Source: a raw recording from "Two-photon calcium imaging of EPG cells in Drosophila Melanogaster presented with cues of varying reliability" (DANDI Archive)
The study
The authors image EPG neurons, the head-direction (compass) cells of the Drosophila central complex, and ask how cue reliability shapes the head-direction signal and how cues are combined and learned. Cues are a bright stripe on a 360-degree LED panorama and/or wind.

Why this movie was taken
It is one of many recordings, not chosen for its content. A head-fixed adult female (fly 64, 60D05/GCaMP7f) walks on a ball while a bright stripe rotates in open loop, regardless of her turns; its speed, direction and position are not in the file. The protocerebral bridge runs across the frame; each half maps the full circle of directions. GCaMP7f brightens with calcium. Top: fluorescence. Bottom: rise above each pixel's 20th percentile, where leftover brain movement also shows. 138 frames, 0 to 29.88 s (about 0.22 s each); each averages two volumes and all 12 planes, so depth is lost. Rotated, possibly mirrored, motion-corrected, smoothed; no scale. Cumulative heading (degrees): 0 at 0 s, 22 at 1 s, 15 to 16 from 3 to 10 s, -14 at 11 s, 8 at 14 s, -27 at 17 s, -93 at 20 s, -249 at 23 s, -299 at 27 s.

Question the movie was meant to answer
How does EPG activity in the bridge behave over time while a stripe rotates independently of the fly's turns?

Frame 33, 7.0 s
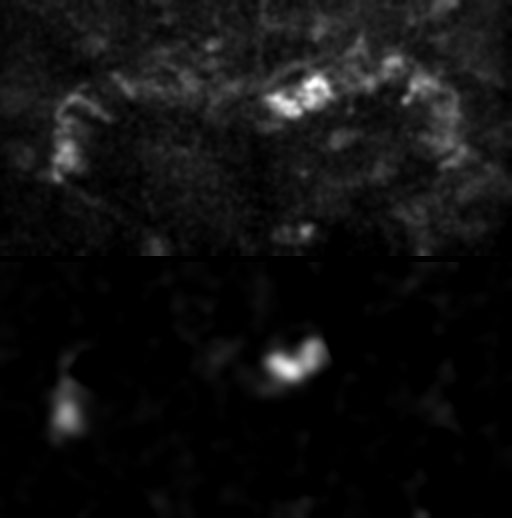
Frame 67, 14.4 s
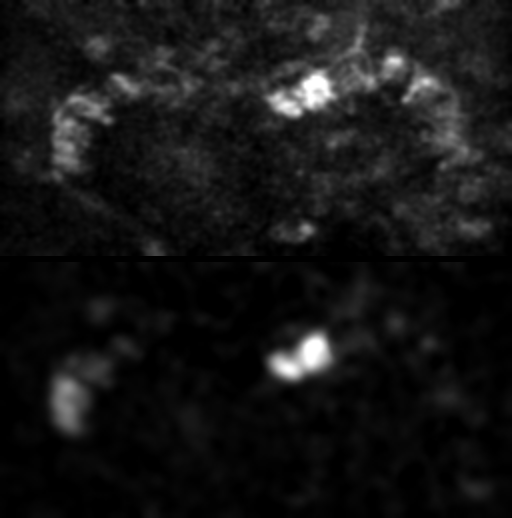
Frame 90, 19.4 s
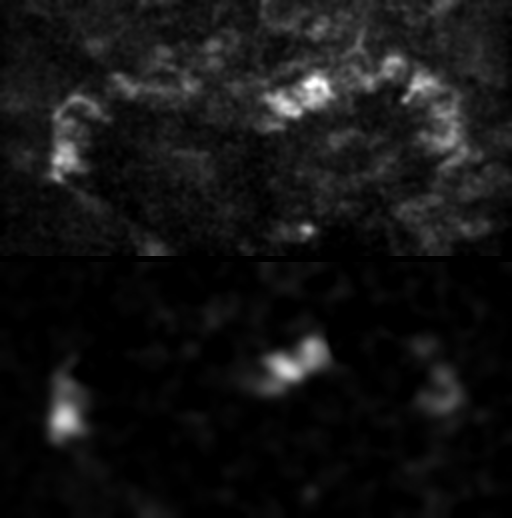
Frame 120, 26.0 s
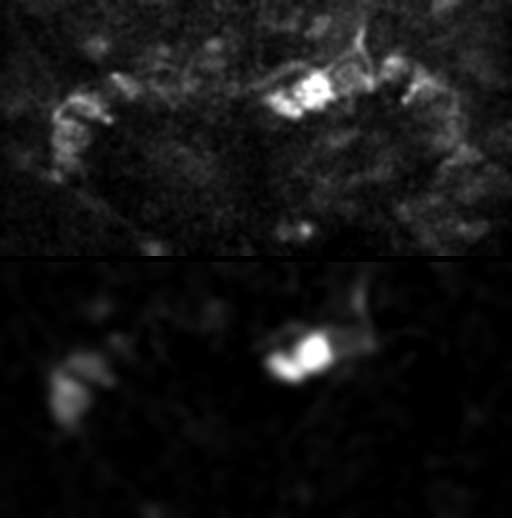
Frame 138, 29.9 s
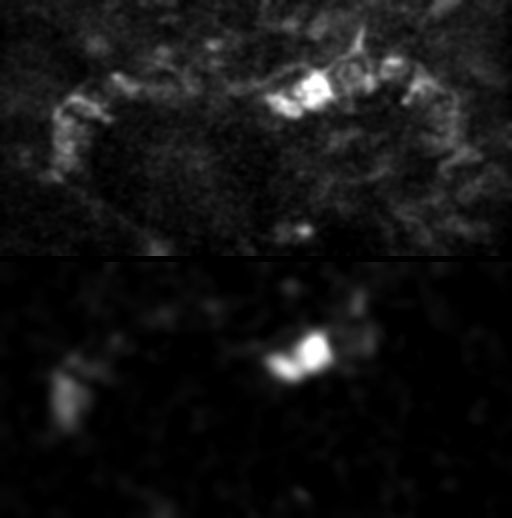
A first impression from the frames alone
The EPG bump keeps its ~3.9 s rhythm but stops circling and rocks over part of the compass while the fly turns. Seen: at 8.5 and 12.6 s the bump returns through the stronger half's outer arm. From about 19.6 s activity instead spreads back outward from the inner glomeruli, over the middle ones to the shoulder (19.6, 20.3, 23.8, 28.1 s), then sweeps inward again. The arm is faint at 19.6 s, almost absent at 23.8 s and faint at 28.1 s. Both halves do this together. Established: a ring attractor should have no end, so a steadily rotating cue should carry the bump round or slip past it. Inference: three periodic cycles with little or no net rotation are a third regime between locking and free slip, in which the bump follows the cue over part of the map and is then released backward. The change accompanies sustained turning. Strong recurrent drive pinning the bump, conflict with PEN input, or changed ring-neuron gain could cause it. Turning alone does not set the size of the return stroke, because similar strokes occur with very different heading changes.

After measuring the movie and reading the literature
Fly compass sometimes rocks instead of circling
In one fly watched in two movies, the compass signal kept time with a circling bright stripe but in some stretches followed it over only part of the compass and then stepped back, and why it did so is untested.

A head-direction network should work as a ring, so a cue circling the fly should carry the activity bump round or slip past it. The first reader saw the bump keep its rhythm but rock over part of the map while the fly turned.

What cannot be tested here comes first: there is no stripe log, no separate depth planes and no perturbation. The cause is therefore untested.

The rhythm is right: handover between the same glomeruli recurs about every 3.8-4.0 s throughout. The change is real but gradual. The outer arm of the strong half peaks at 1.21-1.36 dF/F in the second to fourth cycles and at 0.58, 0.33, 0.39 and 0.33 afterwards. The far half's innermost part, which carries the same directions, falls with it. Net laps are about three between 3.2 and 14.9 s (at least two), uncertain from 14.9 to 22.7 s, and securely zero in two later windows. So two cycles, not three, support the claim; the 19.4 s return begins with the arm lit.

The return is a two-step reset rather than a smooth sweep. A single bump appears one or two glomeruli back in two cycles, coherence drops, and a bump forms on the shoulder. Earlier lapping cycles have even less coherent resets, so part of every lap is inferred across a gap.

The pattern recurs in the other movie of this fly, with no net laps at 18-25.8 s, when heading only wavers by about 30 degrees. Sustained turning is therefore not required. But movement in general may matter: in both movies the shoulder is strong when the fly moves and the arm when it is still. A zero-lap count in the still fly at 4.7-10.5 s is contradicted by the travel index and is not used. Fly 30 laps in 7 of 7 cycles despite large turns. Fly 66 goes back and forth but is not locked to the cue, so it is not a replicate.

Could the processing make this? Averaging two volumes and calcium decay broaden any jump, and averaging 12 planes hides depth changes. They could hide a dim lap, less easily produce the backward single bump. Arm baseline falls 16-23%, though image shifts stay within 0.3 px. Each movie shows only 30 s.

I favour uneven visual grip on the map as the explanation, at about 45%. Visual resetting of the bump is known. Ten searches found no zero-lap cycling under a rotating stripe, but the key 2015 paper and the source's Extended Data Fig. 7 could not be read.

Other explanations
1. Walking or movement state changes which sector is strong, or self-motion (PEN) input conflicts with the cue (about 25%). For: in both movies of fly 64 the arm is bright and the shoulder dim while the fly is still (about 3-10 s here, 5-12 s in rec_15982070), and the reverse when it moves; in closed-loop fly 33 phase runs opposite to heading (0.68 against 0.30). Against sustained turning as a requirement: at 18-25.8 s in rec_15982070 heading only wavers between 10 and 42 deg. Against movement as sufficient: fly 30 laps in 7 of 7 cycles while turning up to 128 deg per cycle. A zero-lap count at 4.7-10.5 s in the still fly of rec_15982070 (-0.07) is not used: the travel index there is -0.6 to -0.95, so steady arm signal probably shifts the vector and hides real circling.
2. The bump laps through a dim arm and calcium decay makes it look like rocking (about 20%). For: the arm lights first at 19.4 s; the 18.8-22.7 s count is ambiguous; travel index never reaches zero. Against: a single bump at G3-G4 on the way back in two later cycles.
3. Focus, depth loss or bleaching (about 5%). For: arm baseline falls 16-23%, template correlation dips to 0.87. Against: distant partner columns fall together, shoulder stays bright, shifts no more than 0.3 px.
4. The stripe itself oscillated (about 5%). Against: unbroken handover timing; Methods describe a rotating cue. No log.

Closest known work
Nearest opened: PMC12321575 (passages), the source. Same cells and stimulus; the bump sometimes follows a shifted cue and sometimes does not. Differs: those are abrupt shifts in closed loop. Left as new: cycles in one fly in which the bump follows a steadily rotating cue part way and nets no lap.
PMC5440168 (passage): says cue jumps can reset the bump, citing two earlier papers; experiments mostly in darkness.
PMC11365315 (passages): ring-attractor model that tracks moving cues and shifts from averaging to winner-take-all with conflict; no zero-lap cycling in the passages read.
PMC12724720 (passage): the only match was closed-loop stripe methods.
PMC5328262 (search abstract only, not opened): model noting that a 270-degree arena is remapped onto the compass.
PMC4704792 (Seelig & Jayaraman): tried, not in the open collection, not read; the likeliest place for earlier rotating-stripe data.

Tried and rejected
Per-half vector unwrapping: normalisations disagree on early laps, so halves were combined and positions resampled. Even then several windows stay ambiguous, including 0.8-4.7 and 25.8-29.7 s of rec_15982070. Whole-return crossfade between the two end states: fits the start, not the G3-G4 stage. Heading as the driver: consistency 0.06-0.28 in the three other-fly open-loop movies, against up to 0.87 with the cue in fly 30 and only up to 0.46 in fly 66. Zero laps in a still fly: dropped because the travel index contradicts it. Fly 66 as a replicate: dropped, because its bump is not locked to the cue.

